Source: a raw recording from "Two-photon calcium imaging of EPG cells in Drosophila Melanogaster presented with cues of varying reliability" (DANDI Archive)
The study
The authors image EPG neurons, the head-direction (compass) cells of the Drosophila central complex, and ask how the reliability of cues shapes the head-direction signal and how cues are combined and learned. Head-fixed flies walk on an air-supported ball with a visual stripe and/or wind as cues.

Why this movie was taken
It is one of many recordings, not chosen for what it shows, and may be uneventful. An adult female (fly 65, 60D05/GCaMP7f) sees a bright stripe rotating in open loop, independent of her turns; its speed, direction and position are not in the file. GCaMP7f brightens with calcium, a proxy for activity. The protocerebral bridge runs across the frame; each half maps the full circle of directions. Top: two-photon fluorescence, mean of 12 planes. Bottom: same view, rise above each pixel's 20th percentile; leftover brain movement also shows there. 138 frames, 0-29.88 s, about 0.22 s apart, two volumes averaged per frame; rigid in-plane motion correction, smoothing, fixed contrast, no bleaching correction. Depth is lost; scale not recorded; the view may be rotated or mirrored. Ball heading (to 27 s) changes mostly over 0-12 s, is nearly constant about 14-18 s, then changes again.

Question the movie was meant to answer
Where along the bridge is calcium raised, and does this pattern change over time while the stripe rotates and the fly turns or stands still?

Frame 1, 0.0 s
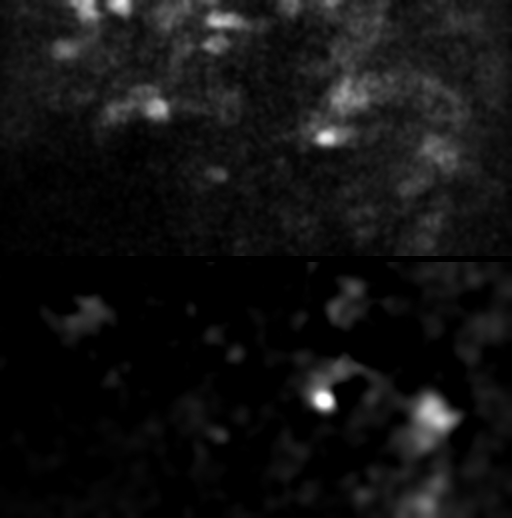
EPG neurons are the fly's compass cells. Each has dendrites in one wedge of the ring-shaped ellipsoid body and sends an axon to one glomerulus of the protocerebral bridge. In other work, local excitation and broad inhibition hold the population to one activity bump, which turning signals shift and visual inputs anchor. Because each half of the bridge maps the full circle, one heading should appear as a matched pair of calcium peaks, one per half (PMC9477501). Here the stripe rotates regardless of the fly's turns, so visual and self-motion signals can disagree, and the bump could follow either, or compromise.

This first moment does not yet give a trustworthy compass reading. In one half, GCaMP7f looks strongly raised in a compact spot near the presumed midline and in a broad patch by the lateral end, with a weak rise along the arch's medial end, and further patches glow well outside the bridge. Another recording of the same fly opens with almost the same pattern, so the spot and lateral patch probably reflect the tissue or focus settling as imaging starts rather than EPG activity. The weak rise at the arch's medial end could be the real bump. The other half shows almost no rise above baseline, so no partner peak is evident yet; it may be weak or poorly sampled.

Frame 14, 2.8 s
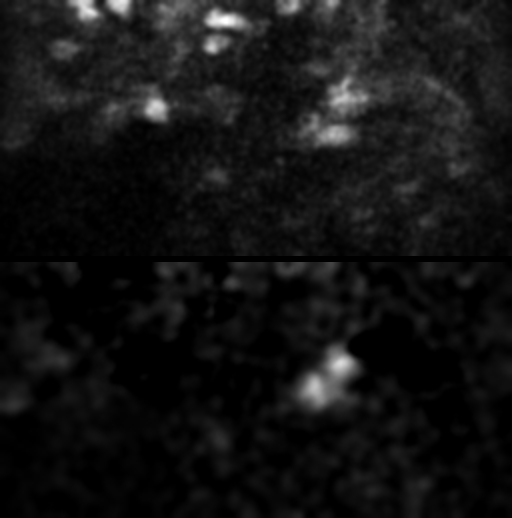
The EPG bump holds near the midline in one half of the bridge while the fly turns well over 60°, so it is not simply following self-motion. From 0.4 s, calcium is raised in two adjoining patches, probably neighbouring glomeruli. The more lateral one fades until the medial one stands almost alone at 1.7-2.4 s, then recovers by 2.8 s, so the bump's extent changes by roughly one glomerulus without any steady travel.

Recurrent excitation could keep the medial cells active while shifting turning or visual input recruits or releases their neighbours. Ball heading changes by about 60° in the first 2 s and 110° more over the next second, which should move a turn-driven bump by several glomeruli, given about 45° per glomerulus (PMC9477501). The stripe is not obviously dragging it either: in three other flies shown a rotating stripe, the bump pattern recurred regularly, about every 2 or 4 s. The two inputs may be cancelling, or both may be driving this bump only weakly.

In other work, the two peaks lie about half a bridge apart, so a medial peak's partner belongs near the opposite lateral end. Only a faint, diffuse rise appears there at 2.8 s, too weak to call a partner.

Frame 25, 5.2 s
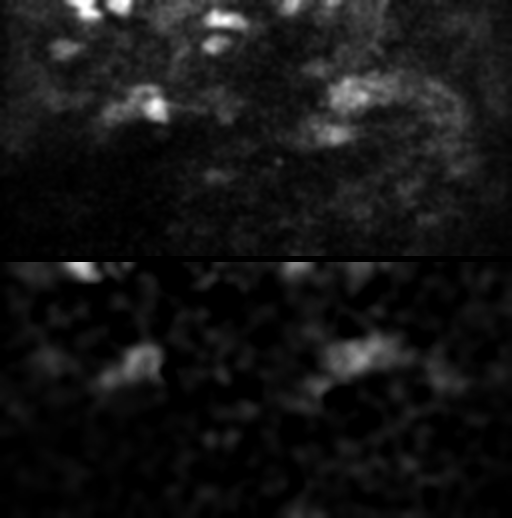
The compass bump begins to travel, and its partner in the other half of the bridge becomes visible. From 2.8 to 4.4 s the two medial patches stay active and trade strength without moving; by 4.8 s the more lateral one leads. By 5.2 s the medial patch has nearly faded and calcium has spread laterally along the arch, moving the bump's centre by about one and a half glomeruli in 0.4 s, while a new rise appears midway along the other half.

The two peaks lie roughly half a bridge apart, as expected for one heading mapped twice. A faint rise near the other half's lateral side from about 3 s supports a partner that was weak or poorly sampled there and now moves medially, so that both peaks shift the same way across the bridge. The steady bright spot beside the new rise stays put, so displacement alone is unlikely.

Excitation has moved to neighbouring EPG neurons while inhibition probably quieted the old ones. What pushed it is unclear: the bump had stayed in place while the fly turned about 110° between 2 and 3 s, then slipped after two seconds of slower turning, about 25° per second. Turning does not simply set its position, and the stripe or a release from conflict between cues could have contributed.

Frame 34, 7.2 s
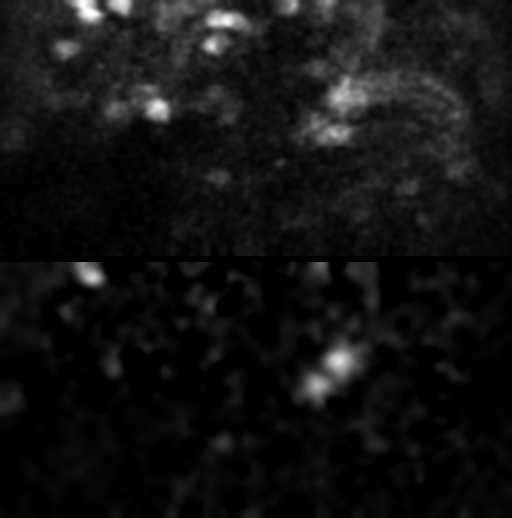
The compass bump leaves the midline region altogether for a moment, then re-forms there, so its travel is not sustained. At 5.4 s the medial patches are near baseline and calcium runs from the arch's medial end to its far lateral side, while the other half keeps its mid-bridge peak and gains a separate patch toward the midline: both copies have shifted the same way, by about two glomeruli within a frame. At 5.7 s a faint medial signal returns beneath a still active arch, and by 5.9 s the rise is dim and spread over the whole half. It then withdraws from the lateral side at 6.1 s and sharpens at the arch's medial end and the adjoining medial patch, brighter by 7.0-7.2 s than at 5.2 s, while the partner fades.

The order of fading suggests that the bump retraced its path, though the medial signal returning while the lateral end was still active leaves a full wrap possible. Probably, competition among EPG neurons briefly loosened, then recurrent excitation and broad inhibition restored a compact bump. A rapidly moving bump, blurred by volume averaging and slow calcium decay, could also look broad and dim.

The fly turned steadily, about 75° per second, yet the bump ended close to where it began. It is therefore not tracking turning one for one unless it has gone right round, and a stripe-self-motion conflict could be responsible.

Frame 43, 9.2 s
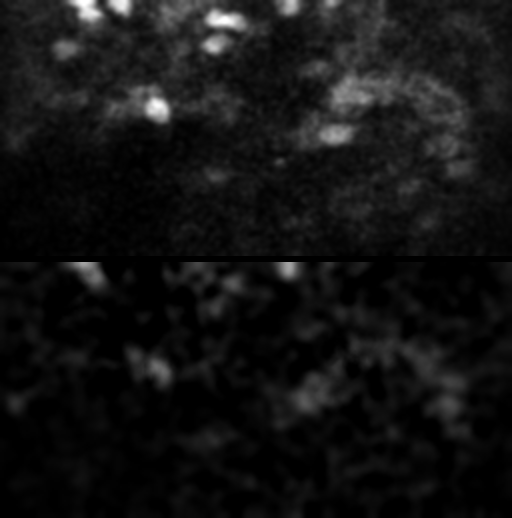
The compass bump first shifts medially by about one glomerulus, then loses its compact form as calcium spreads thinly over the whole half. At 7.2 s the more lateral of the two medial patches is stronger. Its medial neighbour catches up by 7.4-7.9 s and dominates at 8.3-8.7 s, when a faint rise begins at the lateral end. By 9.2 s the medial patch has dimmed to about half its strength, and a weak, patchy rise covers the lateral end and adjoining arch.

The bump may be starting to wrap around the direction map, leaving at the medial end and re-entering laterally. The fly turned about 115° over these two seconds, which could drive such a shift. Against a clean wrap, the medial patch never empties, and the other half shows no clear rise at its midline end, where the partner of a far-lateral peak belongs. A bump that has temporarily lost its competition, as at 5.9 s, fits equally well.

In the other half, calcium appears to rise mid-bridge, a plausible partner for the arch signal, but it overlaps the steady bright spot, whose own slow brightening could mimic activity. The stripe could also be responsible for the shift.

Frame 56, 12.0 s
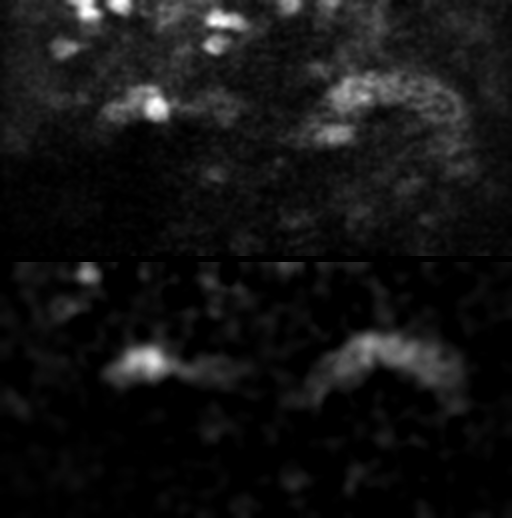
The compass bump gathers near the midline, then swings laterally just as the fly's turning slows. From 9.6 to 10.5 s calcium withdraws from the lateral arch and concentrates medially, and by 11.1 s only two adjoining medial patches remain, the more medial now at least as bright as its neighbour. This could be a wrapping bump completing its circuit, but a diffuse bump collapsing back also fits, since at 9.6 s the medial and arch regions are active together.

The direction then reverses: calcium spreads along the arch at 11.6 s, and by 12.0 s the medial patches have faded while the arch stays broadly active, its centre about two glomeruli further lateral. The partner follows, weak when the first peak is medial and strongest at 12.0 s. It now extends well beyond the steady bright spot, so the mid-bridge rise is real activity, not movement alone.

Excitation has moved to neighbouring EPG neurons in both halves together, but turning does not readily explain it: ball heading changes by only about 10° between 11 and 12 s, while two glomeruli represent about 90°. The stripe's pull, or relaxation of the network once strong turning input stops, is more likely. The breadth at 12.0 s could reflect rapid motion within the averaging time, or weaker competition.

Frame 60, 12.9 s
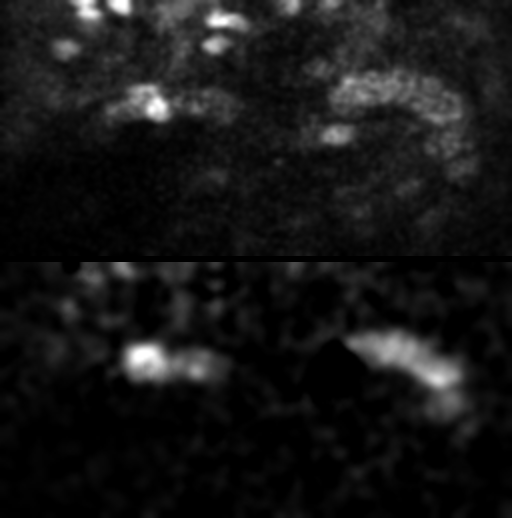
The compass bump firms up and keeps travelling, this time in both halves of the bridge together. In the first half, the rise covering the whole arch at 12.0 s leaves the medial end by 12.2 s and brightens over the crown. Calcium then extends laterally, reaching the far end of the arch by 12.4-12.6 s, and by 12.9 s the strongest activity lies near that end while the medial end sits at baseline. In the other half, the mid-bridge peak loses its lateral flank and a second patch grows toward the midline, so both copies again shift the same way across the bridge.

Neighbouring EPG neurons are probably being recruited on the leading side while inhibition silences those behind. The bump stays wide, about three and a half glomeruli at half height, although its shift is gradual, so blur from a fast sweep is unlikely to be the whole explanation; lingering calcium or weaker competition may contribute.

The whole swing since 11.1 s covers roughly three glomeruli, over 100° on the map, whereas ball heading changes by no more than about 15° in any second. The turn measured at the ball is therefore too small to be the main driver. The stripe or internal dynamics are likelier, and turning may at most have started it.

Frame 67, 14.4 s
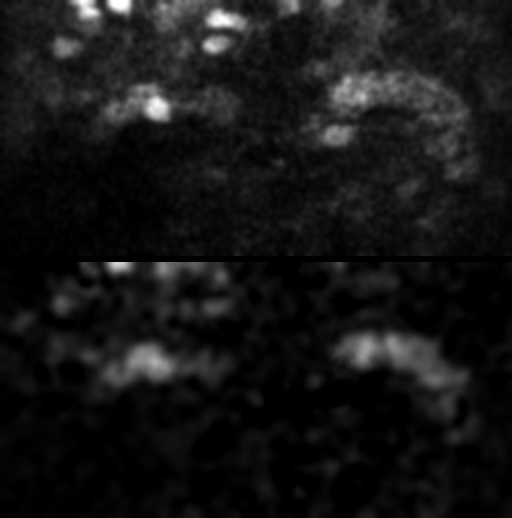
The compass first holds a broad bump while the fly stands almost still, then weakens in both halves of the bridge at once. Until about 13.5 s calcium stays raised from the crown of the arch to its lateral end, reaching slightly further laterally, while the partner keeps its mid-bridge peak and fainter medial patch. A bump this wide that barely moves for half a second argues against motion blur, so many neighbouring EPG neurons were probably active together; in other work the bump spans about two glomeruli at half height (PMC5440168), and here it spans about three and a half.

From 14.0 to 14.4 s both copies dim. The lateral arch loses most, leaving the strongest rise nearer the arch's medial end, while the partner loses part of its medial patch and gains a lateral flank. These matched shifts suggest that the bump is edging back, though uneven fading or slight brain movement could contribute.

Ball heading has been flat since 13 s, so the bump stayed strong for about a second without turning before it dimmed. In other work, bump amplitude varies with turning speed (PMC5440168), so a delayed loss of self-motion drive is possible, but the delay makes it an incomplete explanation. The stripe could be behind the shift.

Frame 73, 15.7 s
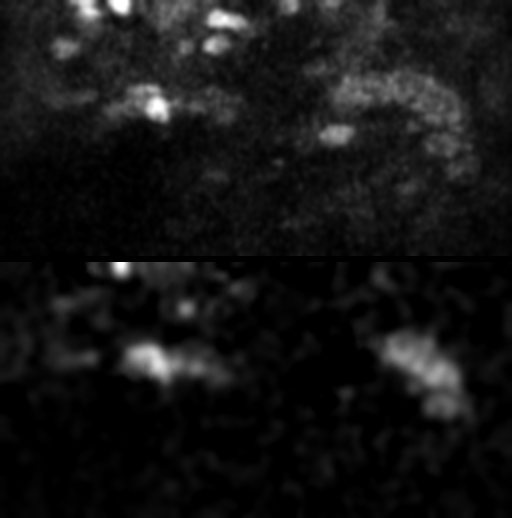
The compass bump recovers, sharpens and moves back to where it was before it dimmed, although ball heading is flat. At 14.6 s activity is still weak and centred toward the medial part of the arch. From 14.8 to 15.0 s the medial arch fades while calcium concentrates between crown and lateral shoulder; this region brightens by 15.3-15.5 s, and activity reaches the lateral end. By 15.7 s the medial arch is at baseline. The partner strengthens too, losing its lateral flank by 15.7 s and regaining a patch toward the midline, so both copies again shift the same way.

The shift covers just over one glomerulus and returns the bump close to its place at 13-14 s. With no turning to integrate, the compass may simply be restoring a stored heading, with recurrent excitation rebuilding the active EPG neurons and inhibition silencing those behind. The stripe could also pull it, but in another fly shown a rotating stripe the bump circled about every 4 s while that fly stood still, and nothing like that sweep appears here. Unexpressed turning signals remain possible. Recovery without turning weakens the idea that lost self-motion drive alone caused the dimming.

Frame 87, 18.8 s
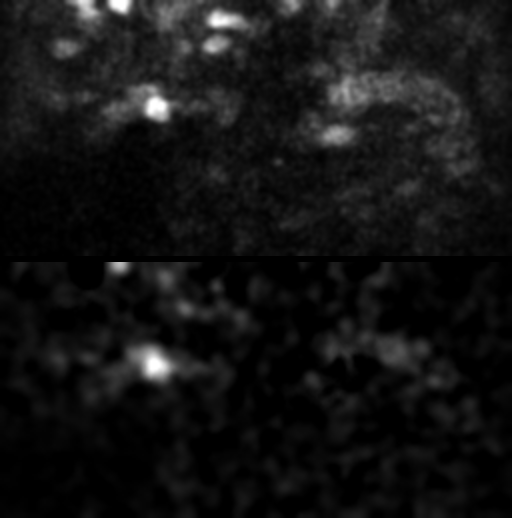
The compass bump nearly stalls for about two seconds, then collapses in one half of the bridge while the fly is still standing. From 15.7 to 17.2 s its activity creeps laterally by no more than about half a glomerulus and peaks at the lateral shoulder of the arch, while the partner keeps its mid-bridge peak and medial patch. With heading flat, recurrent excitation is probably sustaining the bump. So little travel argues against a steadily rotating stripe as the driver, unless the stripe moves very slowly.

Calcium then falls to about a third of its peak between 17.4 and 18.3 s, and by 18.8 s only a weak, patchy rise remains over the crown and medial arch. The partner loses most of its medial patch but keeps a bright, compact peak, so the two copies no longer match in strength. That peak coincides with the steady bright spot, so it may not be bump activity alone. The loss of the partner's medial patch and the residual medial arch signal both hint at a shift back medially.

The fall begins while ball heading is still flat and is mostly over before heading changes by about 20° between 18 and 19 s. Resumed turning is therefore unlikely to have started it. A spontaneous lapse of the recurrent loop, fading drive during standing, or a late conflict with the stripe are all possible.

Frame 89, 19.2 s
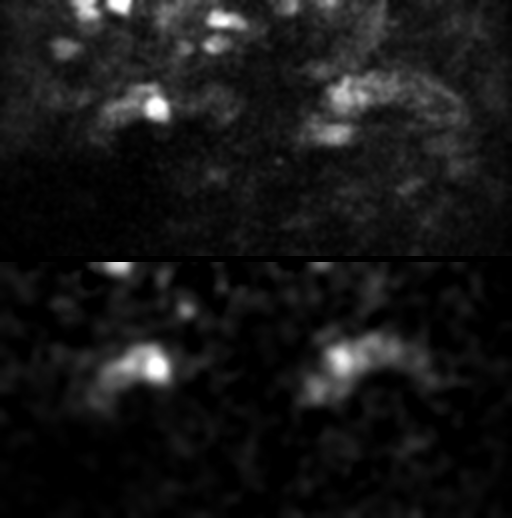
The compass bump re-forms within about 0.4 s, now closer to the midline, so the collapse at 18.8 s looks more like a transition between headings than a lasting loss of the signal. In the first half, calcium rises by 19.0 s at the arch's medial end and in the adjoining, more medial patch. By 19.2 s the arch's medial end is the clear peak, with a weaker tail over the crown, while the lateral shoulder that led at 17.2 s stays quiet.

The partner strengthens too and spreads laterally, well beyond the steady bright spot, so movement alone cannot explain it. Both copies have therefore shifted the same way across the bridge, reversing the earlier travel.

The bump now sits roughly three glomeruli from its 17.2 s position, more than 100° on the map, yet ball heading changes by only about 23° between 18 and 19 s. Turning input, which in other work P-EN neurons supply by exciting neighbouring EPG cells (PMC5440168), may have set the direction but cannot account for the size. The weak phase between the two positions fits a jump better than continuous travel, perhaps as a weakened bump was captured by the stripe or re-formed at a favoured place. Recurrent excitation probably then rebuilt the peak.

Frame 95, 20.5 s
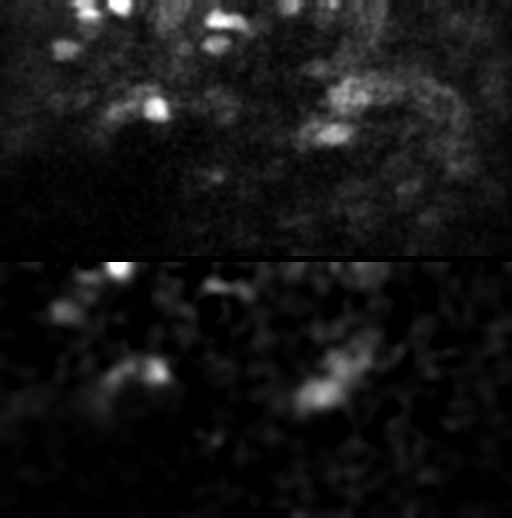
The compass bump holds for about half a second while the fly stands still, then slides medially by roughly one glomerulus as the fly starts to turn. Through 19.8 s calcium stays raised from the arch's medial end over the crown, and the partner remains strong, so the rebuilt bump is briefly stable. From 20.1 s the crown fades while the more medial patch brightens; by 20.5 s that patch leads and only a dimmer rise remains at the arch's medial end.

The partner dims too. Its compact peak loses strength while a lateral flank persists, which fits a shift the same way across the bridge, toward the poorly sampled lateral end.

This gradual handover between neighbouring glomeruli looks like continuous travel, extending the medial shift seen at 19.2 s. Here the timing supports turning as the driver: ball heading changes by only 2° between 19 and 20 s, while the bump holds, then by about 82° over the next second, as it slides. Turning input is probably exciting the medial EPG neurons while inhibition quiets those behind. The match rests on one heading sample per second, so a coincident pull from the stripe is not excluded.

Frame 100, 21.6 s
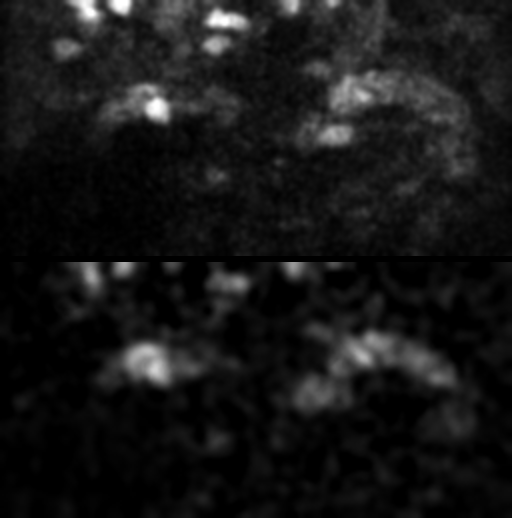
The compass bump finishes its slide toward the midline, then abruptly reverses and breaks out along the arch within about 0.4 s as the fly swings back. From 20.7 to 21.2 s calcium drains from the arch's medial end and gathers in the more medial patch. The partner loses its lateral flank until only the compact signal at the steady bright spot remains, consistent with its moving toward the poorly sampled lateral end.

At 21.4 s a faint rise appears over the medial arch and crown. By 21.6 s activity extends to the lateral shoulder while the medial patches dim. The partner broadens beyond the steady spot and gains a weak extension toward the midline, so both copies again shift the same way, too extensively for movement alone.

Turning is the likeliest driver. Ball heading advances about 82° up to 21 s, while the bump slides medially, and is about 146° back by 22 s, the largest reversal in the record. The bump reverses with it, probably because the opposite set of P-EN inputs now excites EPG neurons on the arch side faster than inhibition or calcium decay clears the old ones. A fast sweep blurred by averaging would also make medial and arch cells look active together. A faint far-lateral rise at 21.2 s keeps wrapping possible, but the crown's early rise and the reversed turn favour a simple reversal.

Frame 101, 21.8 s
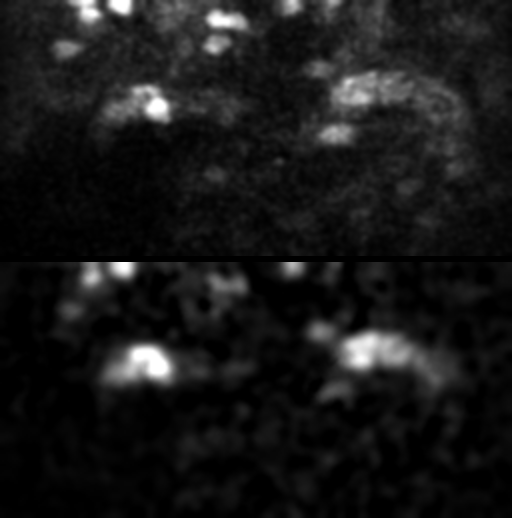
The compass bump re-forms within a single frame, turning the broad activity of 21.6 s into a compact, much stronger peak. Calcium rises sharply from the arch's medial end to its crown, while the more medial patches fall almost to baseline and the tip of the lateral shoulder dims slightly. The partner brightens with it and widens laterally beyond the steady bright spot, while its extension toward the midline weakens. Brain movement would not readily strengthen both copies this much at once.

The broad state was therefore brief, probably a transition between headings in which old and new EPG neurons overlapped. Recurrent excitation then probably amplified the arch cells while broad inhibition silenced the medial ones. The bump now sits about one glomerulus lateral to its 19.2 s place. Fading of the far-lateral rise makes wrapping less likely.

The fly is turning back by about 146° between 21 and 22 s, and the bump has moved some two glomeruli the opposite way from its slide during the preceding turn. Direction and timing both fit turning input choosing the new position, with the bump moving somewhat less than the ball. Fast turning could also explain the added brightness, since in other work bump amplitude varies with turning speed (PMC5440168).

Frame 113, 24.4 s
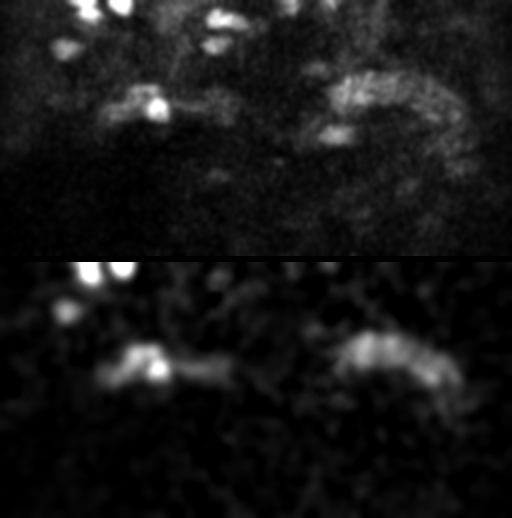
The compass bump holds for nearly two seconds through small turns both ways, then weakens and starts moving laterally after the fly stops turning. Through 23.6 s calcium stays high from the arch's medial end over the crown, its centre drifting by less than half a glomerulus, while the partner keeps a broad mid-bridge peak. The more medial patch only flickers weakly. Recurrent excitation is probably sustaining these EPG neurons while inhibition keeps the medial cells quiet.

Both copies dim by 24.0 s. By 24.4 s calcium has spread to the lateral shoulder, now about as active as the crown, and the partner has lost much of its lateral flank and gained a clear extension toward the midline. These matched changes indicate a real shift in the same direction across the bridge, resembling the weak, broad state of 21.6 s. New EPG neurons were probably recruited before the old ones fell silent, or slow calcium decay makes them overlap.

Ball heading goes back about 23° between 22 and 23 s and forward about 47° by 24 s without clearly moving the bump, then stays flat as the lateral spread begins. Turning therefore does not readily explain this shift; the stripe or drift of the network could.

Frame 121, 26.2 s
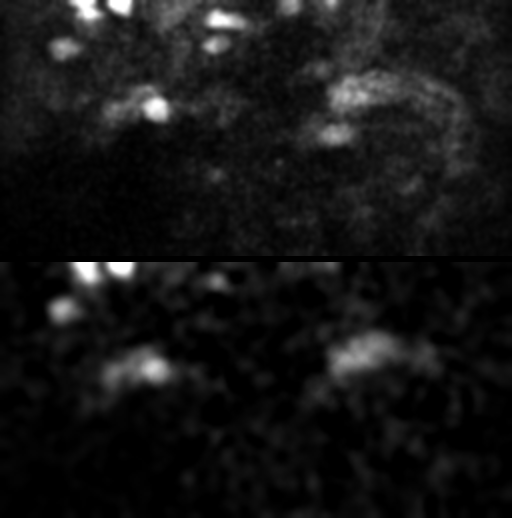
The compass bump completes a short lateral excursion and then retraces it, weakening as it returns, all while the fly's heading on the ball is nearly constant. Through 25.1 s calcium drains from the arch's medial end and favours the outer crown and shoulder, while the partner keeps its extension toward the midline. At 25.3 s the rise spans the whole arch, with a faint signal in the more medial patch. From 25.5 s the shoulder fades, and by 26.2 s a dimmer, more compact peak covers the medial arch to inner crown. The partner loses its midline extension and retains a lateral flank, so both copies reverse together.

The overlap at 25.3 s suggests continuous travel: EPG neurons on the medial side are recruited before inhibition, or calcium decay, clears the lateral ones. The return covers about one and a half glomeruli, roughly 70° on the map, yet ball heading changes by only about 5° between 24 and 26 s. Turning measured at the ball therefore cannot drive it unless brief turns cancel between the one-second samples. A stripe rotating steadily one way should not produce a there-and-back movement either. A brief pull by the stripe followed by recoil, attempted turns that do not move the ball, or drift of a weakly held bump remain possible.

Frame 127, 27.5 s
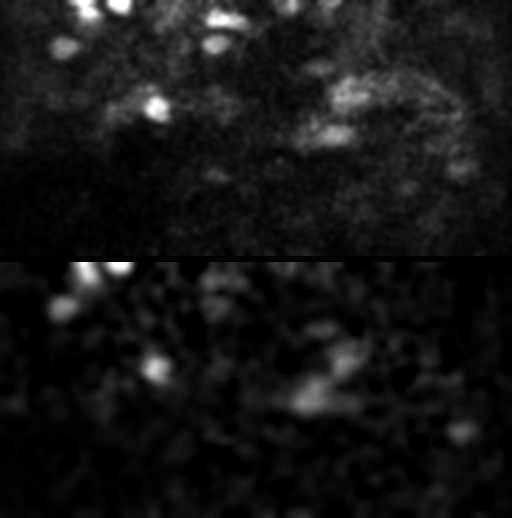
The compass bump keeps travelling medially, handing activity from one group of EPG neurons to the next, as its dimming at 26.2 s hinted. At 26.4 s calcium begins to rise in the medial patches while the arch's medial end still leads. The two are nearly equal by 26.8 s, and the medial side leads from 27.0 s as the crown empties. The partner loses its lateral flank until little but the compact signal at the steady bright spot remains, consistent with a shift toward the poorly sampled lateral end.

This stepwise overlap, lasting under a second, is continuous travel rather than a jump. The fly turns about 57° between 26 and 27 s in the direction that accompanied the medial slide near 20.5 s, and the bump moves a little over one glomerulus, about what that turn predicts, so turning input is a good candidate. It may only be prolonging the movement, because the same medial travel had already begun on a still ball. From 27.3 s the handover stalls, with both regions weakly active.

At 27.5 s a small rise appears at the arch's far lateral end. It could mark the bump starting to wrap, but a single weak spot could also come from brain movement in depth.

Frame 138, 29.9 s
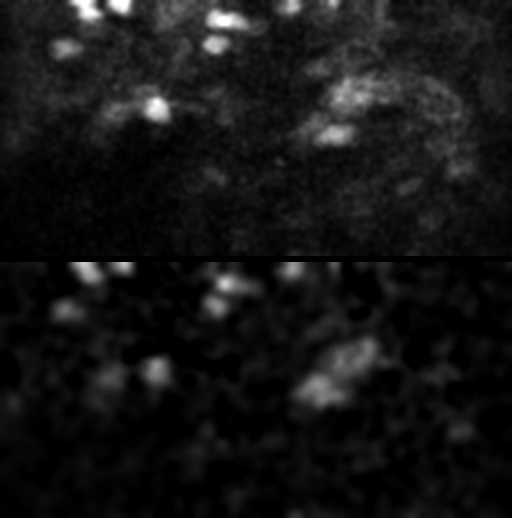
The compass bump may begin to wrap around the map, but it does not complete the circuit: activity settles near the midline and then spreads laterally again. The far-lateral rise seen at 27.5 s persists and brightens by 28.4 s, so it is probably real activity rather than brain movement alone. By 28.8 s calcium reaches from that end up to the shoulder while the medial patch dims only slightly and stays the stronger peak. Because the two ends of the map represent neighbouring directions, the bump may be straddling the seam, and the other half is also faintly raised on both sides of its steady bright spot. The patchy rise over crown and shoulder at 29.0 s fits weakened competition just as well.

By 29.4 s the arch has emptied and the medial patch stands alone, probably because inhibition silenced the competing EPG neurons. At 29.9 s calcium again spreads over the arch's medial end toward the crown, and the partner gains a lateral flank clear of the steady bright spot, so both copies shift the same way. With no ball heading after 27 s, turning cannot be separated from the stripe's pull.

